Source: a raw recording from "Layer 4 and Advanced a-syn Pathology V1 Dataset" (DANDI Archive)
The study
Alpha-synuclein preformed fibrils, which seed Lewy-like aggregates, were injected into mouse primary visual cortex (V1), and neuronal calcium was later imaged there in living mice: in layer 4 at 3-6 months, and in Thy1-jRGECO1a mice at 11-13 months, an advanced stage of pathology.

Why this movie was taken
It is one of many runs collected to follow V1 activity at the late stage; nobody chose it for what it shows. It is a spontaneous activity run, with no stimulus described, in Thy1-jRGECO1a mouse 1161, 12 months after injection. The file does not say whether this mouse got fibrils or was a control. Two-photon imaging of jRGECO1a, a red calcium indicator in excitatory neurons that brightens when they fire; it does not label aggregates. Left: fluorescence, fixed contrast. Right: same field, dF/F above each pixel's 30th percentile in this clip, black 0% to white +34%; drops below baseline are not shown, fine speckle is noise and embossed edges are tissue motion. The clip is 59.6 s from a longer run (raw frames 567-1166 of 3000, 10 Hz), four averaged per frame (0.4 s), rigidly aligned and smoothed, so brief events are blurred. Bleaching is not corrected. Scale not recorded; the picture may be rotated or mirrored.

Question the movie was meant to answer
Which structures, if any, change in calcium signal without a described stimulus, when, where, and singly or together?

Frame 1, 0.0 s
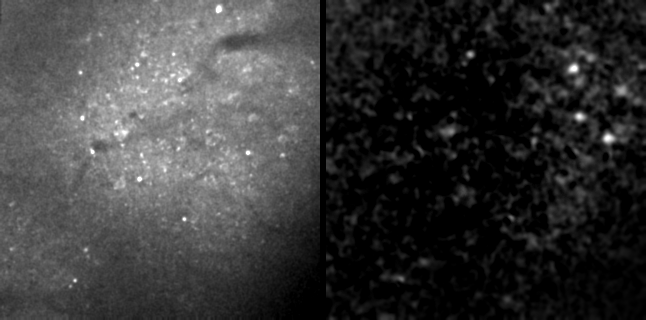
Excitatory neurons in the visual cortex of a living mouse are being watched through jRGECO1a, which brightens when spikes open voltage-gated calcium channels and calcium binds the sensor; pumps and buffers then clear the calcium over roughly a second or less. Faint rounded or ring-like profiles are probably somata whose nuclei contain less sensor, set in a haze of dendrites and axons (neuropil). Dark bands are probably blood vessels, which absorb light and lack indicator. Without a described stimulus, firing should reflect recurrent cortical and thalamic input and behavioural state. The run asks whether these neurons fire alone or in groups at this late age; the mouse's treatment is unknown, so no pathology can be inferred.

At this moment a few neurons are already high in calcium while most are near baseline. Three compact dF/F spots stand out on one side of the field, with a weaker one nearby, and they coincide with dim, soma-like profiles. One frame cannot tell whether these cells are firing now or decaying from earlier spikes. The brightest fluorescent puncta show little dF/F, so brightness alone does not mean activity; they may be lysosomal jRGECO1a or age-related lipofuscin, both known in such cortex.

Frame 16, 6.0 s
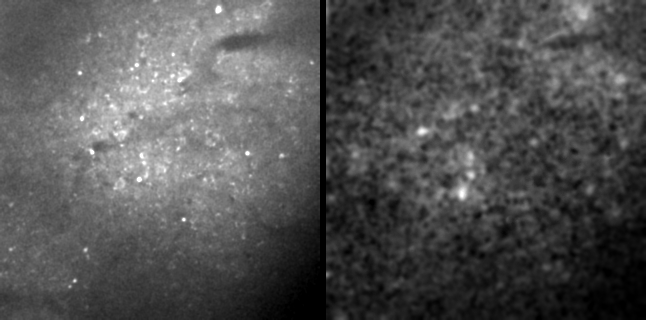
The excitatory neurons that began this clip high in calcium have returned towards baseline, so those first spots were transients: two of the three faded within about 0.8 s, while the third climbed until 0.8 s and was gone by about 2 s, consistent with spiking stopping and calcium being cleared. Other soma-sized spots then light up at scattered places, mostly out of step, although several are raised together at 4.0 s. One soma-like patch beside a small vessel stays moderately raised until about 4 s, which would fit repeated firing, and a different site flares at 3.2 s and fades by 4 s. A compact body then peaks at 5.2 s while the tissue level is about 5% below baseline, so shared brightening cannot explain it.

Much of the tissue brightens together at 6 s, by about 10%, soon after that nearly dark moment. Puncta and vessels keep their outlines and contrast as the diffuse haze rises, so a neuropil calcium rise under shared input, perhaps with arousal, is likelier than a change of focus. In mouse V1, stimulus-independent neuropil changes are known to be coherent over at least 200 µm (PMC5519560).

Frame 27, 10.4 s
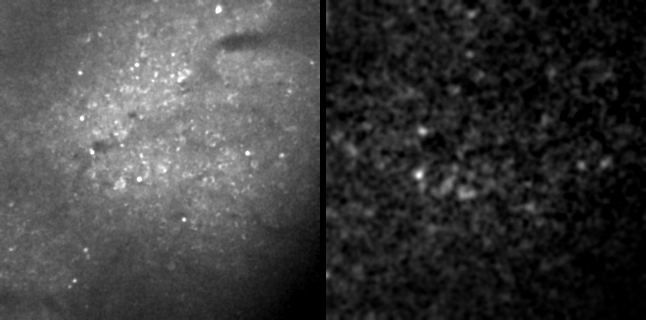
Neighbouring excitatory neurons are mostly taking turns rather than firing as one unit. In the small cluster seen at 6 s, a ring-like soma beside an elongated punctum peaks around 6.8 s and fades, while a second site near it peaks at 7.2 to 7.6 s and is much weaker by 8.8 s. That longer rise probably reflects repeated spiking. Widely separated sites are also raised at 6.8 to 7.2 s, including a ring-shaped soma near the field's edge, so firing overlaps across the field while the neuropil is high. A few sites near the larger vessel follow at 7.6 to 8.0 s, which could be a loose local group. One isolated site then gives one of the strongest signals so far at 8.4 s, alone, and a different soma flares at 9.6 s and is already decaying at 10.4 s.

The tissue-wide level stays near 12% above baseline through 6.8 s, sinks to about 6% by 8.8 s, returns to 12% at 9.6 s and falls to 4% at 10.4 s. Most puncta and vessels keep their contrast through these swings, which favours shared neuropil input over a change of focus. The spot beside the small vessel returns next to a dark patch, so slight sideways movement may add to that one.

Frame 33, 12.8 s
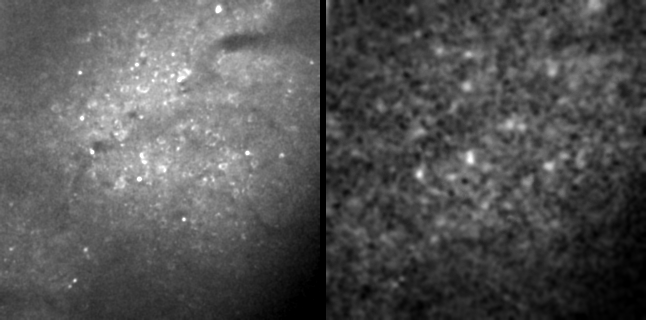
One excitatory neuron probably fires repeatedly here. A ring-like soma in the middle of the field, beside an elongated punctum, emerges at 11.2 to 11.6 s while the surrounding tissue is near its lowest level, climbs to a peak at 12.4 s and is still high at 12.8 s. Because it starts before the field rises, shared brightening cannot explain its onset. The same soma was lit at 6.8 s, and its neighbouring punctum stays in place as the cell body brightens around it, so displacement is unlikely. The patch beside the small vessel also reappears at 11.2 s but fades by 12.8 s, so the two overlap without keeping the same time course. The soma that flared at 9.6 s drops by 11.2 s and recovers by 12.8 s, perhaps a second burst.

From 12.0 s the whole field climbs, to about 11% above baseline at 12.8 s, and several scattered sites join. Shared cortical input could do this: the diffuse haze rises while puncta and vessels keep their pattern, so a focus shift is not needed to explain it.

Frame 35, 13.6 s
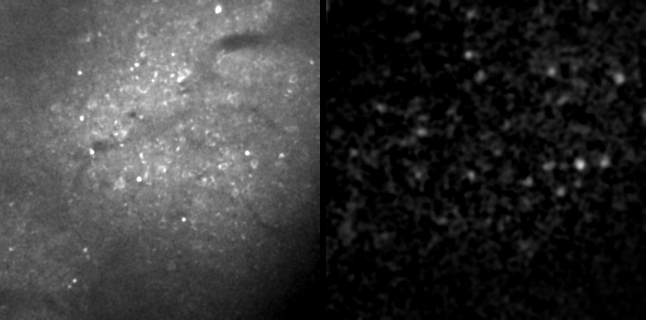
A neuron on the far side of the field probably fires here, and this is one of the clearer single-cell events so far. A ring-shaped soma, dim at 12.8 s, lights up by 13.2 s and stays bright at 13.6 s while the surrounding tissue collapses to near baseline. The spot matches the soma outline and moves against the field level, so a shared rise cannot explain it, and a bright punctum next to it does not change. The same ring was also lit at 4.0 and 10.0 s, as a repeatedly bursting cell would be. Several other sites are raised around 13.2 to 13.6 s, but on different courses: some are already fading while others are still climbing. That fits loosely overlapping firing better than a synchronous burst.

The mid-field soma that peaked at 12.4 s loses most of its signal between 12.8 and 13.2 s. This pace suits calcium clearance: in the visual cortex of Thy1-jRGECO1a mice the signal halves within about 0.11 to 0.18 s of the last response peak (PMC6181368), so a cell can dim within one or two of these averaged frames. The field-wide fall leaves puncta and vessels as they were, so reduced shared input is a plausible cause.

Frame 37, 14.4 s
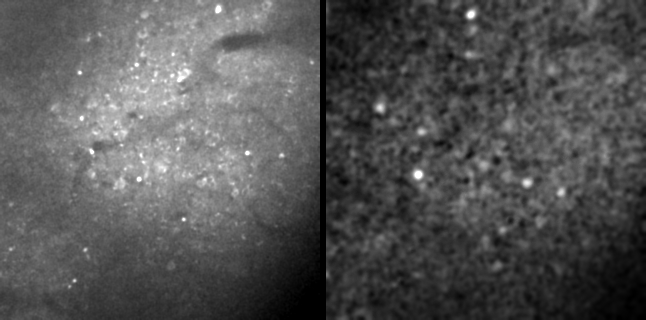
At least five excitatory neurons rise together here, probably an overlapping burst under shared cortical input. Two neighbouring sites, already faintly raised at 13.6 s, are clearly brighter by 14.0 s, along with three scattered ones that also coincide with round or ring-like somata. Most are at least as bright at 14.4 s, while the tissue-wide level climbs to about 11% above baseline. They stand well above that rise, so shared brightening alone cannot account for them. Over 13.2 to 14.8 s, seven to nine of 62 tracked sites are raised at any moment, a number that traces shuffled independently in time reach only in about 1% of frames. The brightest is the soma that flared at 9.6 s and partly recovered at 12.8 s, so this is at least its third rise.

The ring-shaped soma lit at 13.6 s is weak by 14.0 s and hardly visible at 14.4 s, as calcium clearance would leave it, while the bright punctum beside it is unchanged. Puncta and vessels elsewhere also keep their contrast, so the exchange of bright somata is better explained by different cells firing than by cells moving through focus.

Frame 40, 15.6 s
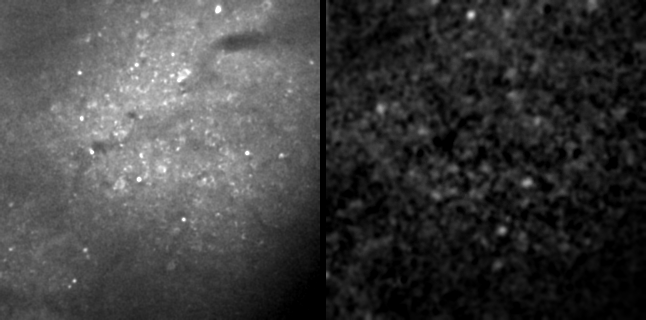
The group of soma-sized sites seen at 14.4 s comes apart in sequence, so these excitatory neurons probably overlap loosely rather than discharge as one unit. Three sites, including the two neighbours, have already dimmed at 14.8 s although the tissue-wide level is still high, so their loss is not just the shared fall. At the same moment another reaches its peak, while the brightest holds until 14.8 s and then drops sharply by 15.2 s. A further site, only faint at 14.4 s, brightens by 14.8 s and stays prominent at 15.2 s as the field sinks, which makes it the best candidate here for a cell with its own burst; it is weaker at 15.6 s.

As the field falls from 11% to about 4% above baseline by 15.6 s, one neighbour's ring-like soma fades with its calcium while the other neighbour's signal partly recovers, probably through renewed spiking. Puncta and vessels stay as they were through this fall, so tissue returning to depth is not needed to explain it. A soma near the field's border, raised since 14.0 s, keeps its signal while most of the group has faded, perhaps by continued spiking.

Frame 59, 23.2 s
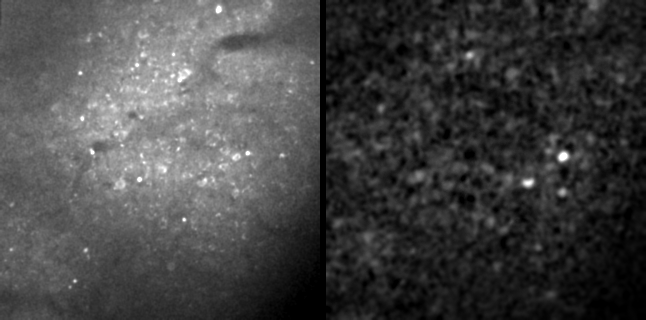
Two neighbouring excitatory neurons are probably firing together at 23.2 s: both rise from 22.4 s and peak at 23.2 s. Both dF/F spots match soma outlines that have brightened in raw fluorescence, while the bright punctum next to the stronger one barely changes, so this is unlikely to be a focus effect. The weaker of the pair was also raised at 14.0 to 15.6 s, so it may have fired twice. A third soma beside them is on its own schedule: raised at 18.0 s, strong from 22.0 s, when the surrounding tissue has dipped, to a peak at 22.4 s, and much weaker at 23.2 s. It is one of the better candidates for its own repeated bursts.

The tissue-wide level nearly vanishes at 16.8 s, then peaks at 18.4, 20.8 to 21.2 and 22.8 s with falls between. Several separated somata stand out at 18.0 to 18.8 s, including the one that flared at 9.6 and 14.4 s, but few at 20.8 s, so a field rise need not bring strong somatic firing. A small spot raised at 18.4 s dips at 19.6 s and then stays raised from about 20.4 s; the tissue slips slightly sideways at 20.8 to 21.6 s, but by too little to account for that signal.

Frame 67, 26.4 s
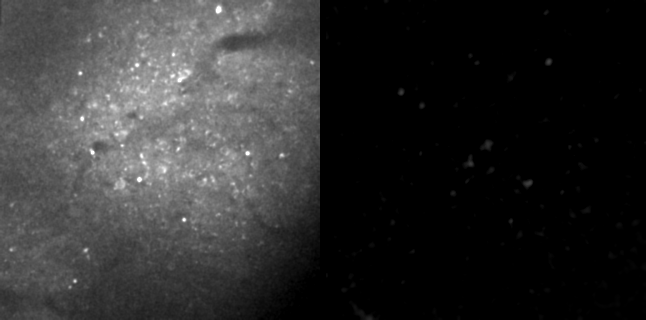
One of the two neighbouring excitatory neurons bright at 23.2 s probably fires again here without its partner. Both somata dim by 23.6 s and blend into the background by 24.4 s, even as the surrounding tissue brightens, so this loss is not just the shared level falling. The pace suits calcium being cleared after spiking stops. The weaker of the pair then climbs again from 25.2 s, peaks at 26.0 s while the field collapses, and is weak again by 26.4 s. Its partner stays dark, so although they rose together at 23.2 s, they are not locked. The stronger cell's ring disappears from raw fluorescence as its calcium falls, while the bright punctum beside it stays the same, which argues against a change of focus.

Elsewhere, a ring-shaped soma appears at 24.4 to 24.8 s, weakens by 25.2 s and fades soon after, plausibly a separate brief burst. Fixed puncta around it keep their places, so it is a cell lighting up rather than tissue sliding past. By 26.4 s nearly all sites and the neuropil level have fallen together, to about 4% below baseline, which could be reduced shared input.

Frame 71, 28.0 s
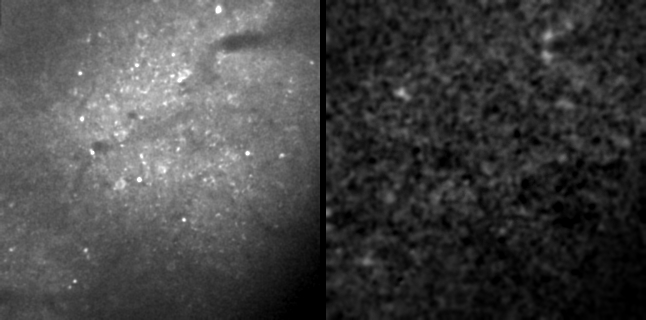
A scattered set of excitatory neurons or neurites may become active together just before the wider neuropil brightens. Several compact sites emerge at 26.8 s, while most surrounding tissue is still near its lowest level, so the shared rise cannot explain their onset. Two adjoining sites beside a soma-like patch then strengthen at 27.2 s, suggesting overlapping bursts. By 28.0 s most sites have sunk into the raised background, while one that was already faint at 26.4 s persists, so any grouping at the start is not maintained.

The tissue level climbs steadily, from about 2% below baseline at 26.8 s to 6% above it at 28.0 s. Common cortical input or arousal could raise neuropil calcium this way, and as the haze rises, ring-like somata stand out less against it. Puncta keep their contrast over the same second, so a depth change is not supported. Two bright spots flanking a dark notch at the larger vessel's edge at 28.0 s remain ambiguous, because even slight tissue or vessel movement matters at such a sharp border.

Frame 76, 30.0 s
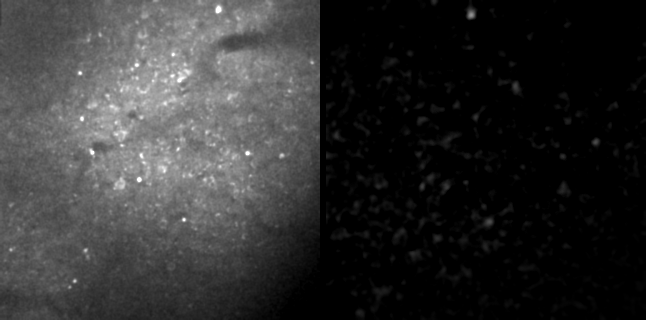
Two mid-field structures probably fire in overlapping bursts. The first emerges at 28.4 s and peaks at 28.8 s; the second joins then and peaks at 29.2 s. Both dim sharply by 29.6 s, and by 30.0 s the first is nearly gone and the second faint, a pace that calcium clearance could produce. They stand far above the tissue level, which was already high before they appeared. A faint bridge between them may mean one neurite links them, but that is a guess.

The first is the ring-like soma beside the elongated punctum that also lit at 6.8 and 12.4 s. The punctum stays put while the cell body brightens around it and fades again, so this is better read as the same neuron bursting again than as tissue shift.

The neuropil level stays raised to 29.2 s, then falls to about 2% below baseline by 30.0 s. Ring-like somata stand out more as the haze drops, but puncta barely change, so reduced shared input is a likelier cause than focus. One soma near the field's border holds its signal through this fall, making it a candidate for independent activity.

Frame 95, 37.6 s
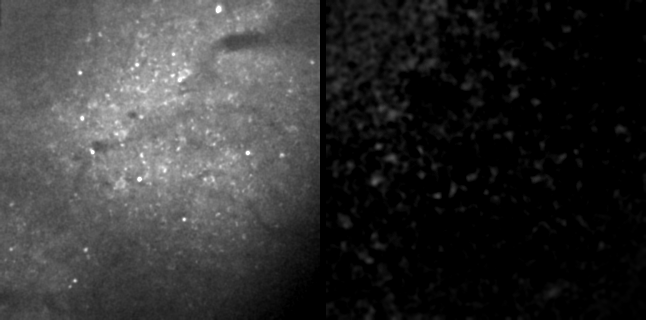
Individual excitatory neurons probably fire in turn here. One soma, the third member of the neighbouring trio that was strong at 22.4 s, peaks again at 32.4 s while the surrounding tissue is about 4% below baseline, then is gone by 33.6 s. By then a different compact site near the field's edge is lit, with a weaker signal at the soma-like patch beside the small vessel. With the neuropil level so low, shared brightening cannot explain either strong site. The tissue level then sinks to about 9% below baseline at 34.0 to 34.4 s, the deepest lull so far, when almost no site stands out.

By 35.2 s the tissue has brightened, more at the flanks than in the middle, and several nearby sites stand above it, among them the ring-shaped soma of 13.6 s and, by 35.6 s, the stronger cell of the pair that fired at 23.2 s: a possible local group under shared input. Most leave faint traces at 36.4 s, after the field collapses, as decaying calcium might. The partial rise at 37.6 s is stronger in one corner; its oddly straight border falls on a video compression block, so only the broad gradient can be biological. Puncta keep their contrast through the lull, so a focus shift is not supported.

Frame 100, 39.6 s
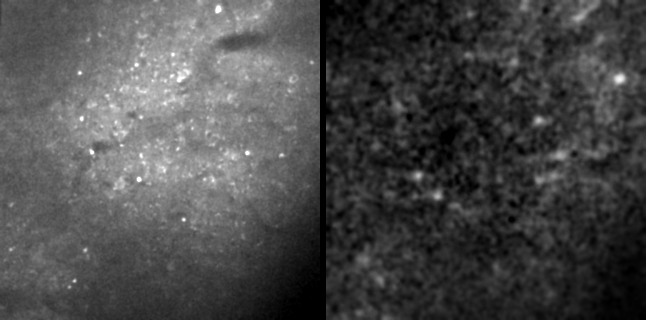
Two excitatory neurons, or parts of them, probably fire in overlapping bursts while their surroundings are quiet. One soma-sized site, barely raised at 37.6 s, climbs to a peak at 38.4 s and is almost gone by 39.2 s. A second, nearer the field's edge, brightens mainly at 38.4 s and is already fading at 38.8 s. The neuropil level is 1 to 3% below baseline throughout, so shared brightening cannot explain either, and the rise and decay suit calcium entry and clearance.

The tissue then brightens from 39.2 to 39.6 s, and a different neuron near that edge flares within one 0.4 s step. Its ring-shaped soma becomes distinct in raw fluorescence while the puncta beside it stay the same, so it is probably bursting under shared input; the same cell was lit at 7.2 and 21.6 s. Several weaker sites also appear, one of them at the stronger soma of the pair that fired at 23.2 s. Some are sideways streaks, and the tissue does slip slightly sideways between 38 and 40 s, so their shape is less reliable than the ring's. The earlier pair has faded by then, so the active cells change rather than being re-recruited together.

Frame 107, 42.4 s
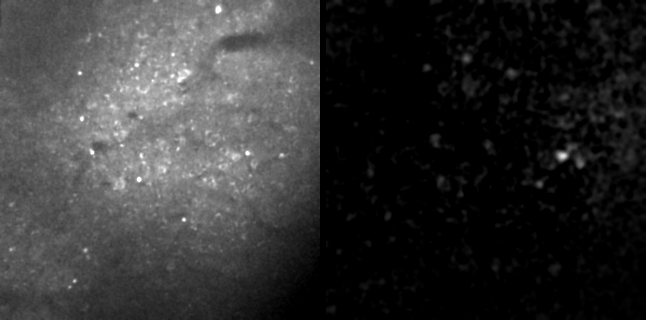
A local group of excitatory neurons probably fires in overlapping bursts here. Two sites emerge at 40.8 s; by 41.6 s they are the ends of a short arc of about five, far above the tissue level. The group does not shut down as one: the strongest site dims sharply at 42.0 s, while one inside the arc is still climbing and is the brightest at 42.4 s, when the neuropil is nearly silent and its neighbour is fading. That late rise cannot be shared brightening.

These are familiar cells. The strongest site is the soma that fired alone at 26.0 s, and the late one is its partner from 23.2 s; the ring-shaped soma of 13.6 s is raised as well. At 23.2 s the pair peaked together, but here one leads the other, so any coupling between them is loose. The late soma was also weakly raised at 39.6 to 40.4 s. Soma rings brighten in place beside puncta that do not change, so a local depth change is not needed to explain the arc. The ring-shaped neuron near the edge peaked at 40.0 s and was gone by 40.8 s, a pace that suits calcium clearance.

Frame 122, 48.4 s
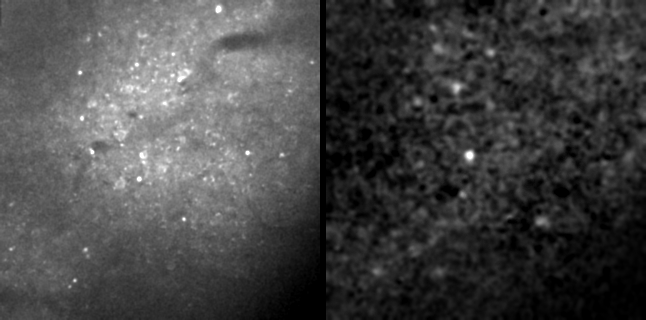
Excitatory neurons, or parts of their neurites, probably take over from one another here. The late soma in the arc peaks at 42.8 s, stays strong at 43.2 s after its neighbour has faded, then is gone by 44.4 s, so it outlasted the group and may have kept spiking. At 44.4 s a different set of about five sites, mostly mid-field, peaks within the same 0.4 s while the tissue level is only about 2% above baseline. That makes it one of the better candidates so far for joint firing that is not just a field-wide rise. Its brightest member is only a faint trace at 45.6 s, as calcium clearance could leave, while another site that joined at 45.2 s persists and a new one appears.

From 46.0 to 47.6 s nearly every pixel falls below baseline, to about 9% below at 46.4 s. Puncta lose only about 5% of their contrast, so this is mostly a loss of diffuse haze; a lull in shared cortical input would lower neuropil calcium this way.

When the field returns at 48.4 s, one member of the 44.4 s group is brighter than before. It is the mid-field ring-like soma beside the elongated punctum, already lit at 6.8, 12.4 and 28.8 s, which probably bursts again.

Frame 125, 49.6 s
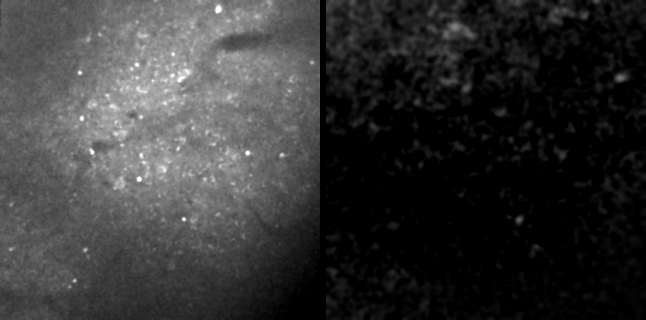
Excitatory neurons, or parts of their neurites, probably keep firing in turn as the 48.4 s activity breaks up. The very bright mid-field soma is weaker by 48.8 s, while the neuropil level is still high, and is lost by 49.2 s, as calcium clearance would do. As the round cell body fades, only the elongated punctum beside it remains, unmoved. Two other sites, faint at 48.4 s, are brighter at 48.8 s and still visible at 49.2 s, so they do not share its time course.

Two more sites emerge by 49.2 s, one beside a steady punctum and one near the field's edge, at the ring-shaped soma that flared at 40.0 s. Both remain visible at 49.6 s while most tissue falls to or below baseline, so shared brightening cannot explain them. That fall takes one 0.4 s step and spares much of the tissue beyond the larger vessel, so it is not uniform. Ring-like profiles stand out more as the haze drops, but puncta change little, so a regional fall in shared input is likelier than a change of depth.

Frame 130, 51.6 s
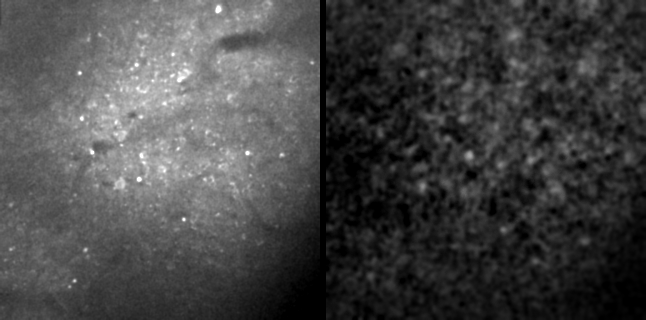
A scattered set of excitatory neurons, or parts of their neurites, probably fires together just before the neuropil brightens, as at 26.8 s. About five compact sites, most of them already faint at 50.0 s, all peak at 50.4 s while the tissue level is still about 1% below baseline, so shared brightening cannot explain them. One is the soma that fired on its own schedule at 22.4 and 32.4 s, and another was in the 44.4 s group. They weaken by 50.8 s and blend into the rising background by 51.2 s, a pace calcium clearance could produce. Ring-like profiles are softer by 51.6 s, but this matches the rising haze; puncta keep their contrast at the onset, and the slight sideways motion is far too small to produce these signals.

Another site emerges at 50.8 s, peaks at 51.2 s and is fading by 51.6 s, perhaps a separate brief burst. The brightest site at 51.6 s is again the mid-field soma beside the elongated punctum, in a weaker event than at 48.4 s. The edge site lit at 49.6 s faded within about 0.8 s. The neuropil level climbs steadily to about 7% above baseline at 51.6 s, as shared input could cause.

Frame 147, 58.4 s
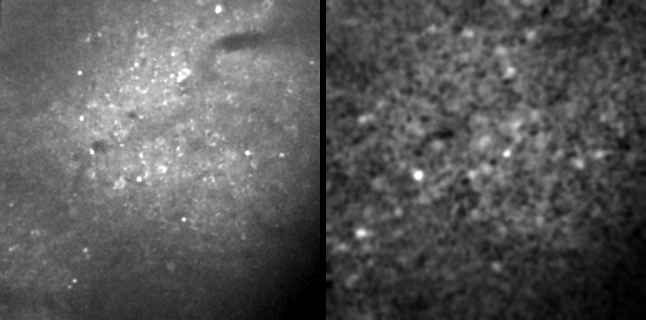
Excitatory neurons are probably firing one after another, before several somata brighten together at 58.4 s. The neuropil level has fallen to about 2% above baseline by 52.8 s, yet one compact site stands out there and peaks at 53.2 s; by 54.0 s it is nearly gone and a different site, itself peaking at 53.6 to 54.0 s, is brightest, followed by a third at 54.4 s. Shared brightening explains none of these. After a quieter second around 55.2 s, a soma-like site climbs to a strong, isolated peak at 56.4 s and fades over the next 0.8 s, and another near the border of the field is bright at 57.6 s. So single neurons keep bursting even when the field is otherwise quiet.

At 58.4 s the whole tissue rises to about 12% above baseline, and two well-separated somata far exceed it. Neither was evident at 57.2 s, so they are probably co-firing under shared input. One is the soma that also flared at 9.6, 14.4, 18.4 and 40.0 s, each time with the tissue level high. Its ring reappears in place while puncta keep their contrast, so a depth change is not needed to explain the pair.

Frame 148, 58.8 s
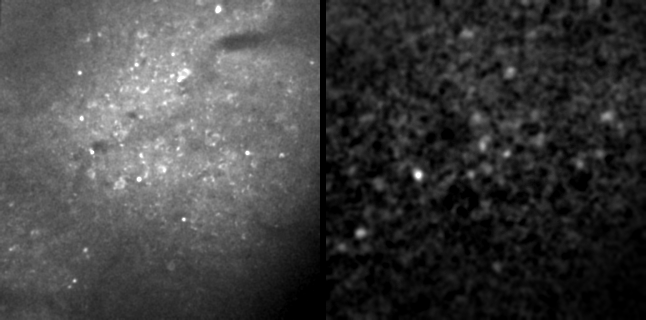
The two separated excitatory neurons that lit at 58.4 s probably remain high in calcium as their surroundings go quiet. Measured against its surroundings, one soma is at its peak at 58.8 s while the other has weakened only a little, so the larger fall in the second cell's dF/F is mostly the background dropping beneath it. The neuropil level falls from about 12% to 5% above baseline within this 0.4 s step, so shared brightening cannot explain the signal that remains. Both soma profiles stay visible and the puncta around them are unchanged, which strengthens the case for overlapping firing.

Other sites follow their own courses: one mid-field site dims along with the background, whereas a two-lobed site beside it and a site on the far side of the field gain contrast, so they probably began firing later. Reduced shared input could quiet the neuropil. Some mid-field rings look sharper as the haze falls, as rings do whenever the background drops here, so this is not evidence of a depth change.

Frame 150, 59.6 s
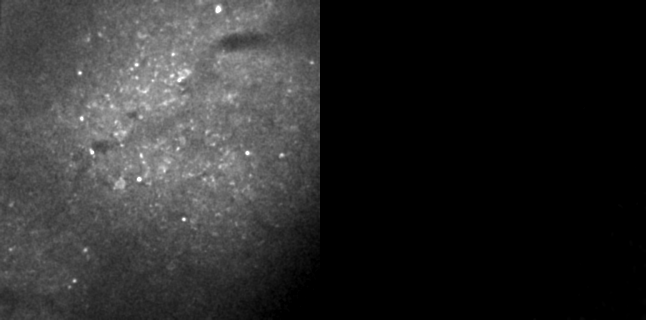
The two separated somata bright at 58.8 s are probably clearing calcium by 59.2 s, when the stronger has lost about half of its contrast and its partner is only a trace in dF/F. A mid-field site and another across the field lose less, so the cells keep separate time courses even as the whole field falls.

By 59.6 s virtually every pixel is below its baseline, about 11% below on average, where the dF/F map shows nothing. Puncta keep their contrast against the haze, and the larger vessel dims in proportion to the tissue around it, so what has gone is mainly the diffuse signal, together with the fading somata. That pattern fits a deep lull in neuropil calcium, like those at 34.4 and 46.4 s; it does not suit a depth change, a uniform drop in brightness, or bleaching, which would be too slow. The blank map still cannot show that every neuron is silent, because drops below baseline are hidden. The clip thus ends with scattered firing that is partly coordinated: many cells burst alone, but more overlap, and more often when the neuropil is high, than chance would give.

